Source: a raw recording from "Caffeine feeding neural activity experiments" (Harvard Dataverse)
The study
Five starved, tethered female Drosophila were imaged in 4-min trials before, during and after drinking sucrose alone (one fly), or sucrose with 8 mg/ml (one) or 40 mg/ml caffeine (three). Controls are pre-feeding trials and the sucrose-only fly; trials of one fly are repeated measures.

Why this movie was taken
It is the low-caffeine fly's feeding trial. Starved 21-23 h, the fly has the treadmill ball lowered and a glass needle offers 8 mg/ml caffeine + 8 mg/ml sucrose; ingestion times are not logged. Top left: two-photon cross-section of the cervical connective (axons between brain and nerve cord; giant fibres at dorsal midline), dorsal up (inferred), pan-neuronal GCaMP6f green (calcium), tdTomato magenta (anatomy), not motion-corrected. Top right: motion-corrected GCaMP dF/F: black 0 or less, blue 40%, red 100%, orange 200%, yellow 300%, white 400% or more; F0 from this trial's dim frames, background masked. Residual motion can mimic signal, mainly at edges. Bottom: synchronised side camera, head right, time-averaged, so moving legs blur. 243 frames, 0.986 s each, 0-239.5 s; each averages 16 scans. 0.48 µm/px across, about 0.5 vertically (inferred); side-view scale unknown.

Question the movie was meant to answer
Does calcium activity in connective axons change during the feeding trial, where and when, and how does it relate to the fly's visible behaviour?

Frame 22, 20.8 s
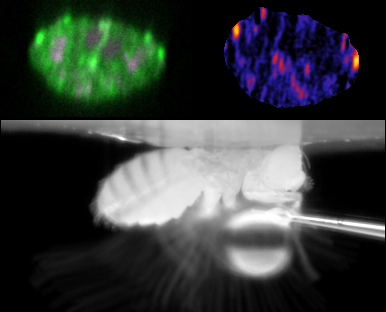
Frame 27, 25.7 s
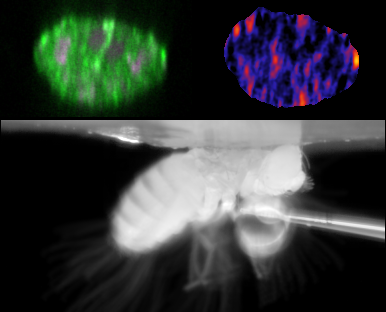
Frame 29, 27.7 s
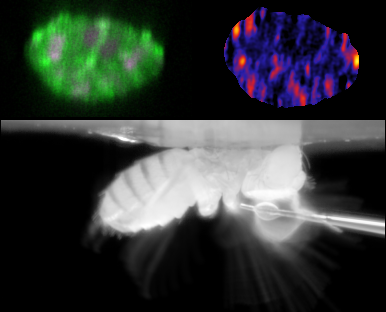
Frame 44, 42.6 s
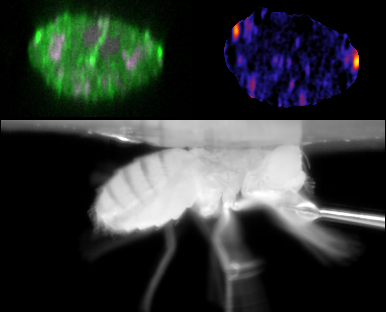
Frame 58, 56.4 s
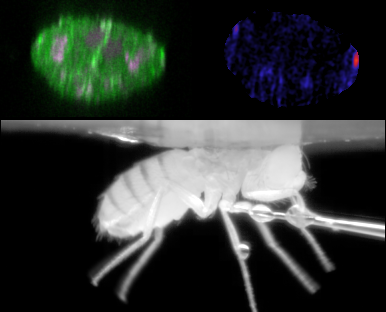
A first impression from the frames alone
Lateral axon pair is on with a straight abdomen and off with a flexed one, largely apart from leg effort. Frames: the pair is strong with a straight abdomen (7.9-42.6, 118.8-120.7, 179-186, 194-195 s). It is weak or absent with a flexed abdomen during hard struggling (11-13, 192, 197.9, 210.8-239.5 s). It switches on within about a second of straightening near 179 and 194 s, and declines as the abdomen dips at 186.1 s. Earlier frame counts in the notes agree, and tracking of leg movement is weak. Inference: these axons may carry a tonic abdominal-posture command, abdominal proprioception, or an arousal state that also lifts the abdomen. Against: the link was weak in the same fly 25 min later, and both groups lie at the rim.

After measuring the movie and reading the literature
Paired neck axons switch on with movement bouts
Two mirror-image groups of nerve fibres on the flanks of a fly's neck connective switch on together, usually as the fly starts moving and lifts its abdomen, but a raised abdomen alone does not predict whether they stay on.

A starved, tethered fly was imaged in cross-section through its neck connective while a needle offered caffeine and sucrose. The first reader saw two mirror-image axon groups on with a straight abdomen and off with a flexed one.

What no test here settles is cause. The axons are unidentified, nothing was manipulated, and frames average about a second.

The pair is real. Left and right correlate at 0.96, and GCaMP at the tracked spots rises 1.7-2.3 fold while tdTomato stays flat. The signal is in the uncorrected image too, so averaging or registration alone is unlikely to make it. Yet the connective slides sideways at 35 of 38 pair onsets, so some contribution from displacement is not excluded.

The abdomen relation is partly there. In this movie the pair is on in 95% of frames with the abdomen highest and under 10% with it lowest, and abdomen explains more of the whole trial than leg motion does (R2 0.32 v 0.10). At onsets the abdomen lifts in 34 of 38 cases across three movies and two flies, about half being expected by chance. But level is a poor guide. From frame 60 to 75 the abdomen is fairly straight and the pair silent. The switch near 179 s comes with almost no change in angle; the mouth has just separated from the needle. One third of large abdomen raises (11 of 32) bring no pair onset.

Movement rises at 32 of 38 onsets, so onset counts do not favour movement over lifting. What favours movement is level: in the sucrose fly motion explains 73% and abdomen none, and in the same fly 25 minutes later 32% against 2%. In that later movie a modest abdomen effect survives motion (partial -0.31) but not removal of whole-connective activity (-0.15, p=0.14). The main exception is frames 201-243 of this movie: the fly flails, abdomen low, and the pair stays near 0.2 while a ventral spot brightens. That is one episode in one fly.

My reading, at about 55%, is a bilateral axon group tied to movement state, with abdominal lifting as a usual component of bout onset. A true abdominal-posture signal stays possible at about 20%. The claim covers two flies; in a third, almost motionless, no distinct pair was seen.

The source passages read describe caffeine waves and individual axons, not this. The nearest work, Aymanns 2022, already shows many connective axons following behaviour more than joint angles. Full-rate regression on abdomen, proboscis and legs across all trials, with passive abdomen bending, would decide.

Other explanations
(a) Abdominal-posture command or proprioception: for, 34 of 38 onsets with a lift and a graded effect in both movies of this fly; against, 60-75 s and the 179 s onset, 11 of 32 abdomen raises without a pair onset, no level effect in the sucrose fly, and in this movie high-passed partial r falls to -0.11 (p=0.44) once connective shift is included. About 20%.
(b) Displacement or focus artefact: for, shift rises at 35 of 38 onsets and is the best single predictor here (R2 0.46); similarity to the drinking-state plane changes at frames 7 and 181. Against, 1.7-2.3 fold GCaMP change with flat tdTomato; pair off in 60-75 and 100-108 at image similarity close to on periods; at 1.5-4 px shift the pair still spans 0.02-1.86. About 10% as main cause; a contribution is not excluded.
(c) Feeding/proboscis state: pair low with mouth on the drop or proboscis out (frames 1-6, 140-173, 177-180), both sharp onsets follow release. Against, also low with proboscis folded (60-75, 201-243). Judged by eye, not scored. About 10%.
(d) Slow state or caffeine uptake by the end: not separable, since 201-243 is one episode and ingestion was not logged. About 5%.

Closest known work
Nearest: PMC9605690 (opened, passages), Aymanns 2022, about 100 descending neurons in the same connective cross-section. About 60% encode walking, spread through the dorsal connective; two prominent head-grooming pairs (lateral and medial-ventral); rest DNs medial and at the lateral extremities; joint angles add very little beyond behaviour. Same: behaviour-state axons at mapped positions. Differs: descending only, on a ball, no feeding. Left as new: the abdomen lift at onset of a lateral pair, and its silence during suspended flailing (one episode). 
PMC10076225 (opened, passages): ascending neurons encode walking, rest, grooming, proboscis extension; leg and abdomen angles tracked; lines with major abdominal-ganglion innervation excluded. 
PMC6197219 (opened, passages): left-right MDN axons correlate at about 0.93; differs, backward walking. 
PMC9411199 (opened, passages): source. PMC10168698 (abstract only): brain-wide activity with walking.

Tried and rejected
Rejected as sole cause: edge motion (flat tdTomato); abdomen level (60-75 s, sucrose fly); leg motion in this movie (201-243). Lag: signal about 1 frame after angle, broad and weak, does not settle cause. Specificity of the angle link: the pair is among the 1.3% most negative pixels here, but 12% of pixels are more negative at 25 min and 75% in the sucrose fly. Could processing produce it? Roughly 1-s averaging and calcium decay blur order, so command and feedback cannot be told apart; motion correction can leave rim errors, but the signal is also in the uncorrected raw panel; F0 from dim frames scales size, not timing; dF/F was recovered by inverting the colour map and is clipped at 0. Leg motion is a blur-area proxy disturbed by droplets (ball sharpness on the ball); angle segmentation is imperfect; spots in the other fly are matched by position only. My first draft called frame 27 second-most flexed and said all quiet stretches were silent; both were wrong or too strong and are corrected.

